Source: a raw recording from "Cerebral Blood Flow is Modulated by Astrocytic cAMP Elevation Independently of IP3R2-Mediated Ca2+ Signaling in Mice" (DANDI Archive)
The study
BPAC, a bacterial enzyme that makes cAMP under blue light, is expressed in mouse cortical astrocytes by AAV. The authors ask whether raising astrocyte cAMP changes vessel diameter, and whether this needs calcium release through IP3R2. Controls, IP3R2 knockouts, startle and whisker stimulation serve as comparisons.

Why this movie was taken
It is one of several 25 ms pulse recordings in bPAC and control mice; another file shows the same mouse. Female C57BL/6j, 10 weeks, ketamine-xylazine; somatosensory cortex from above, one-photon macroscope. Albumin-mScarlet labels plasma, so surface vessels are bright; astrocytes, cAMP and calcium are not shown. Left: fluorescence. Right: smoothed change from the first 18 s, -5% black to +5% white, mid-grey none. Bright lines along both walls mean widening, dark lines narrowing; one of each means movement. Slow, even vessel brightening can come from background bleaching. The pulse is expected at about 19 s, but is not stored or clearly visible. Clip 0-119.2 s, 150 frames, about 0.8 s apart, each averaging 4 raw frames; an excerpt of a longer recording. Sideways shifts were corrected and broad brightness changes divided out. No scale.

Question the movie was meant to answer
Does the diameter of surface vessels change after the blue-light pulse, and if so, in which vessels, in which direction and when?

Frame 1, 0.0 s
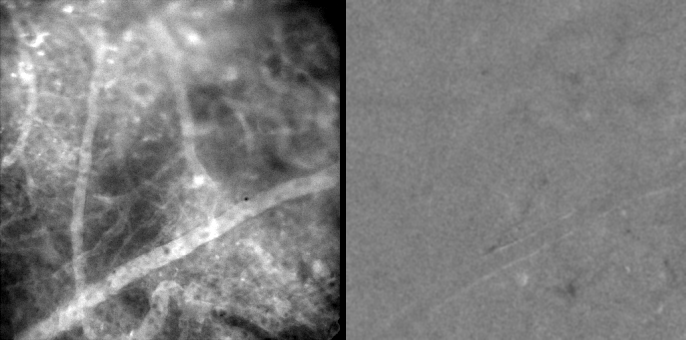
The cortical surface circulation is at its pre-stimulus resting tone here. Albumin-mScarlet fills the plasma, outlining one large pial trunk that crosses the field obliquely, narrower vessels that run up to it, and a hazier mesh of small vessels in the tissue beneath. Pial arteries set their diameter through rings of smooth muscle: cytosolic calcium drives contraction, while potassium, prostaglandins, nitric oxide and other dilator signals relax it. Veins have little muscle and change calibre more slowly. Astrocyte endfeet, unseen here, wrap the penetrating and parenchymal vessels and can release vasoactive signals. The experiment will ask whether a blue pulse, raising cAMP in astrocytes through bPAC, alters this tone.

The trunk is already not perfectly still. Faint bright lines run along parts of both its walls, so it is slightly wider now than its own average over the first 18 s; a sideways shift would instead pair one bright wall with one dark. The long side vessels show no such wall lines. With no pulse yet expected, this is probably spontaneous vasomotion or slow drift in tone, and it hints that the trunk is an artery, though one frame cannot exclude a vein. Any later response must exceed this baseline fluctuation.

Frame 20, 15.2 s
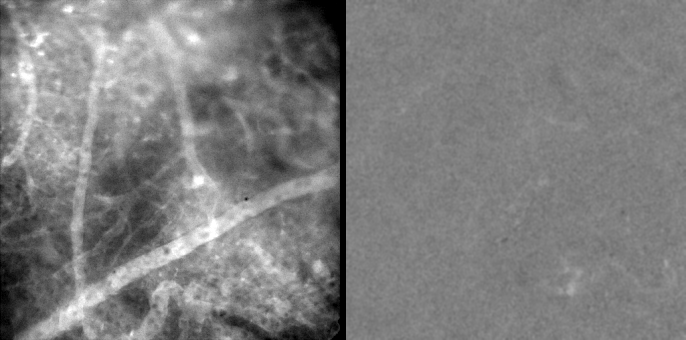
The cortical circulation is still unstimulated, yet both the trunk and a small vessel beside it fluctuate on their own. The trunk, about 2% wider than its baseline average at 0 s, slims to about 1% below it by 3 s and then mostly stays within 1%. Its separate stretches change together without a sideways shift, so this is probably a real swing in calibre, from wall tone, blood pressure or breathing. It does not tell artery from vein.

The small curved vessel in the tissue beside the trunk consists of two close, parallel strands, too narrow to resolve their walls. Both carry less plasma signal at about 1 to 5 s, both gain near 10 s, and they are close to baseline by 15 s. Smooth muscle relaxing and re-tightening could do this, but so could passing red cells displacing plasma, because the albumin label reports plasma content here rather than width. Patches in the tissue on the trunk's far side also brighten, dim and brighten again, perhaps for the same reason. A bPAC response should outlast or exceed these swings.

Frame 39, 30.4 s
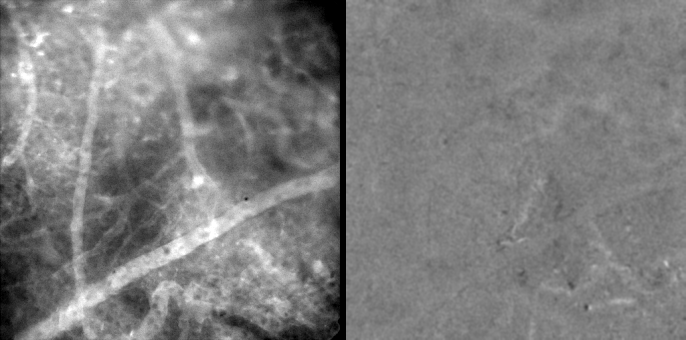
The trunk widens briefly at 20.0 to 20.8 s, about 1 s after the expected pulse, along its whole visible length and together with the nearest long side vessel. Both trunk walls gain plasma signal as the width rises about 2.5%; it then undershoots to about 2% below baseline at 24 s and is back by 27 s. A focus change would dim the inner margins, and nothing shifts sideways, so a short real change in calibre is more likely, from blood pressure, breathing or smooth muscle. Because a similar swing came at 0 s, astrocyte cAMP need not be the cause.

Two plasma changes begin just before the expected pulse. A short capillary-like streak in the tissue on the trunk's far side switches on at 17.6 to 18.4 s and stays on, perhaps as red cells leave it and plasma fills it. A blurred, arching vessel between a long side vessel and the trunk gains faintly from 16 s, is clear at 22.4 s and keeps part of that gain. It probably lies below focus, where widening or fewer red cells would appear as a hazy band. The small curved vessel keeps fluctuating, plasma-rich at 23 and 30 s and poor at 28 s.

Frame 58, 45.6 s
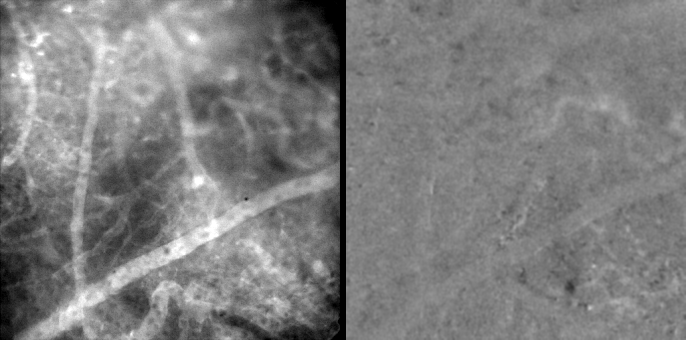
The blurred arching vessel takes a second, larger step in plasma signal, nearly doubling its gain between 40.8 and 43.2 s, about 22 s after the expected pulse, and then holding it. The first, smaller gain had persisted faintly through the 30s. The step is local and well above the trunk's slow brightening, so bleaching alone explains it poorly. Smooth muscle relaxation in a deeper vessel, perhaps through astrocyte cAMP, could do this, but so could a depth change or fewer red cells displacing plasma.

The trunk keeps swinging: it is about 1.3% narrower than baseline at 31 to 34 s, widens by almost 2% at 39 to 40 s with brief bright lines on its walls, and is narrow again by 42 s. This repeats the pattern of the brief widening at 20 s, which makes a spontaneous rhythm more likely than a response to one pulse. The small curved vessel is plasma-poor at 40.8 s and plasma-rich at 44 s. In the tissue on the trunk's far side, one patch loses its signal from about 38 s, while the capillary-like streak dips at 41 to 42 s and recovers by 45 s.

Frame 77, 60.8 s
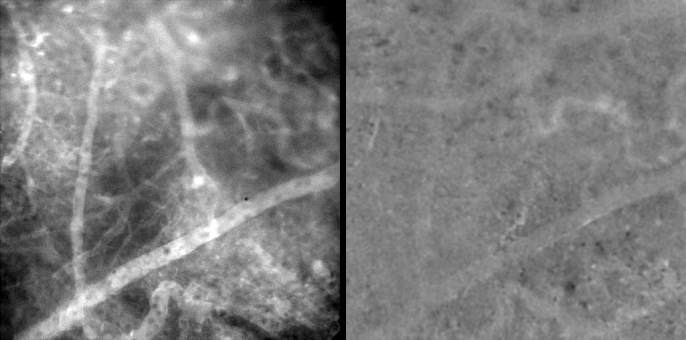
The blurred arching vessel holds its plasma gain, with only a brief dip near 55 to 56 s, so this change outlasts the small vessel's swings. Sustained relaxation in a deeper arteriole, possibly downstream of astrocyte cAMP, would fit, but slow depth drift or a lower haematocrit would too. In contrast, the capillary-like streak on the trunk's far side switches off within about 2 s at 51 s, after some 30 s filled. So abrupt a loss fits red cells re-entering a single capillary better than graded muscle tone.

The trunk swings again, from almost 2% below baseline at 51 s to almost 2% above at 59 s. One stretch widens more, by about 4% from 57 to 62 s, because a bright line appears on one wall only; local one-sided widening or a fine vessel filling beside that wall could do this. A short stretch of the outlying side vessel likewise gains signal along one side from about 50 s. The nearest long side vessel brightens faintly and widens a little with the trunk. The small curved vessel is plasma-rich at 57.6 to 59 s and fading at 60.8 s.

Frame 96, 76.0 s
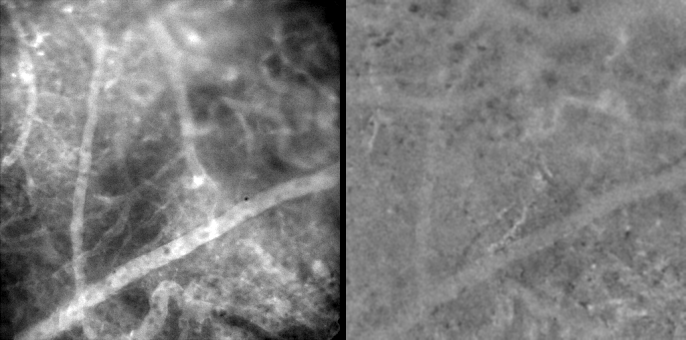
The small curved vessel enters a longer plasma-rich phase than any earlier one. It is near baseline at 64 to 67 s, gains from about 69 s and stays high to 76 s. Its smooth muscle may be relaxing for longer, or fewer red cells may be entering it; its width is too small to decide. The bright spot at its upper end gains signal too, and by 76 s a bright line lies beside a dark one on the adjoining side vessel, so slight local displacement may contribute there.

Two other fine vessels change at almost the same time. The capillary-like streak on the trunk's far side refills with plasma at 70 to 73 s, while a fine vessel in the tissue between the curved vessel and the nearest long side vessel starts to lose signal from about 71 s. Opposite changes within seconds suggest red cells rerouting between branches rather than a uniform dilation, though nothing here tracks the cells. The blurred arch keeps its gain, and the outlying side vessel still shows its one-sided gain. The trunk loses its one-sided wall line by 68.8 s and fluctuates within about 1% of baseline, while its lumen brightens slowly as background bleaching would produce.

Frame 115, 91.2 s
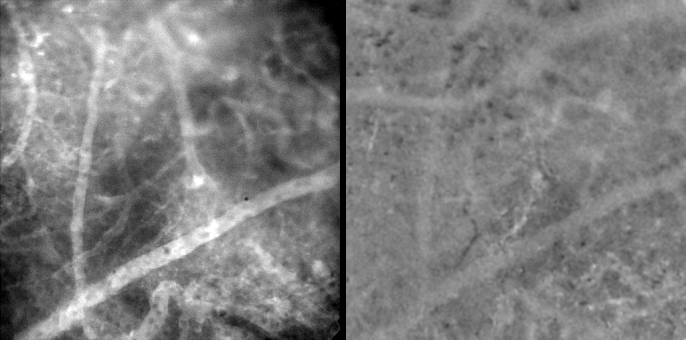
The small vessels now hold the states they have just entered. The curved vessel stays plasma-rich, strongest near 86 s, so this phase clearly outlasts its early swings. The fine vessel between it and the nearest long side vessel keeps losing signal along a thin dark line, which deepens from 77 s to a plateau by about 88 s. Local narrowing or more red cells displacing plasma could explain this loss; no sideways shift accompanies it. The capillary-like streak on the trunk's far side stays filled. Such opposite, lasting changes argue against uniform dilation and fit red cells being shared unequally among fine branches.

The blurred arch keeps its plasma gain almost unchanged, with only small flickers, so a deeper vessel that had dilated shows no clear return of tone. The trunk makes another swing, from nearly 2% below baseline at 78 s to nearly 2% above at 83 s, and is near baseline again by 89 s. It therefore shows no sustained change of calibre. Broad hazy bands elsewhere strengthen slowly, which bleaching or focus drift could produce.

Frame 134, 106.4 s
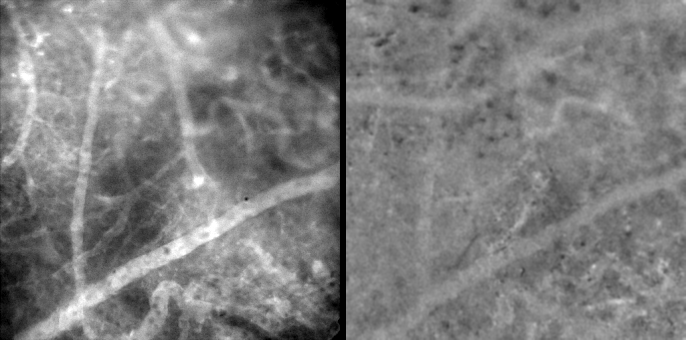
The blurred arch gains a little more plasma signal on top of a level it had held, with both limbs slightly stronger from about 96 to 102 s and easing by 106.4 s. A deeper vessel that widened in steps and then held would fit, as would a lasting fall in its red cell content; slow drift in focus could mimic either. A thin vessel beyond the arch also appears around 98 to 102 s, so the change is not confined to one branch.

The small curved vessel remains plasma-rich, while the fine vessel between it and the nearest long side vessel reaches its deepest loss near 101 s and then begins to recover. The capillary-like streak on the trunk's far side stays filled throughout, without the abrupt switching it showed earlier. The trunk continues its small swings, about 0.7% wide at 96 s and nearly 2% narrow at 105.6 s, too brief to count as a sustained constriction. The dim margin beside the trunk lies in the tissue just outside its wall and has been building since about 40 s, so it does not show the wall moving inward.

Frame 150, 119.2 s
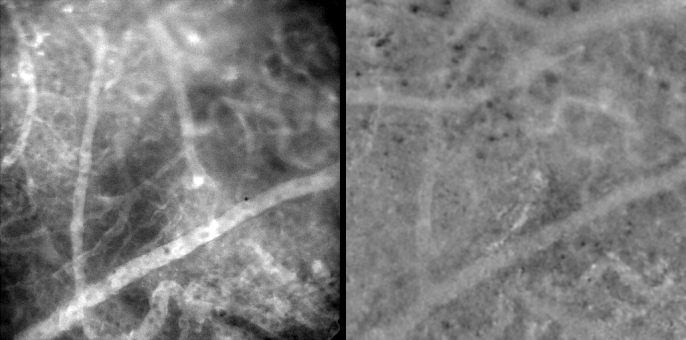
The cortical circulation ends the clip with the same local fluctuations, and the trunk and nearest long side vessel have shown no clear, sustained diameter response about 100 s after the expected pulse. The trunk is slightly wide at 110 s, about 2% narrow at 116 s and recovering by 119.2 s, within the range of its earlier swings. Its lumen and that of the nearest long side vessel brighten further, as background bleaching would produce, while the dim margin in the tissue beside the trunk simply persists.

The blurred arch is strongest near 113 s, eases slightly, more so in its limb nearer the trunk, and still keeps most of its gain at the end. That fits a lasting change in a deeper vessel's calibre or red cell content, or a lasting change of focus. The small curved vessel stays plasma-rich, while the fine vessel between it and the nearest long side vessel has regained about half of its lost signal, so that deficit is reversing. On the trunk's far side, the capillary-like streak empties between 114 and 119 s. A weak, delayed cAMP effect on small vessels remains possible, but this recording alone cannot separate it from spontaneous changes in flow.

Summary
Cortical surface vessels set their calibre through mural muscle tone, which endothelial, neuronal and astrocytic signals can adjust. Here albumin-mScarlet reports plasma only, so vessel width and plasma content are seen but cAMP and calcium are not. The trunk swings by 1 to 2.5% about its baseline throughout, the nearest long side vessel partly following: wide at 0, 20, 39, 59 and 83 s, narrow at 3, 24, 51, 78 and 116 s. The 20 s widening, about 2.5% and about 1 s after the expected pulse, is the largest but lasts under 2 s and is followed by narrowing. A blurred, probably deeper arch gains plasma in steps, faintly from 16 s, clearly at 22 s and again at 41 to 43 s, and keeps the gain. A small curved vessel fluctuates, then stays plasma-rich from 69 s. A capillary-like streak switches on and off, first on at about 18 s. Spontaneous calibre swings and shifting red cell content, with some focus drift, probably explain most of this.

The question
This movie answers the question partly. For the trunk and nearest long side vessel, no clear, sustained diameter change followed the expected pulse: trunk width, averaged over later 20 to 30 s periods, stays within about 1% of baseline. The brief widening at 20 s cannot be assigned to the pulse, because its time is not stored and a similar swing came at 0 s. The main vessels of two control mice changed by less than 1% at that moment, but one of them swung by about 3% before any pulse, and a second recording of this same mouse showed no such widening. Other work finds that trains of blue light alone can dilate surface arterioles, but not veins, in naive mice (PMC5290324), so controls matter. Small vessels did change in plasma content, the arch and the curved vessel upward and one fine vessel downward. The arch and the streak began to change just before the expected pulse, and none of these small vessels has a reliably measurable width. Lasting changes of about 1% or less in large vessels remain possible.

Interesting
1. The trunk's width fluctuates rhythmically, most strongly at a period near 9 s, within the 0.05 to 0.25 Hz range studied as vasomotion in awake mouse brain (PMC12361817). I am moderately sure of the rhythm, less of its cause, since blood pressure or breathing under anaesthesia could drive it. Recording both alongside smooth muscle calcium would test this.

2. The capillary-like streak filled at 18 s, emptied at 51 s, refilled at 70 to 73 s and emptied again after 114 s, while a fine vessel elsewhere lost plasma from 71 s and had half recovered by the end. This may be red cells rerouting around brief stalls, which in other work can last minutes and recur in the same capillary (PMC12340613). I am fairly sure of the switching, not of the cause. Two-photon imaging of red cell flux would decide.

3. The arch gained plasma in steps and held it while the trunk kept oscillating about its baseline, suggesting that deeper vessels may be set independently of surface ones. Confidence is low because focus may drift. Repeated z-stacks, or a fixed reference label at that depth, would separate the two.

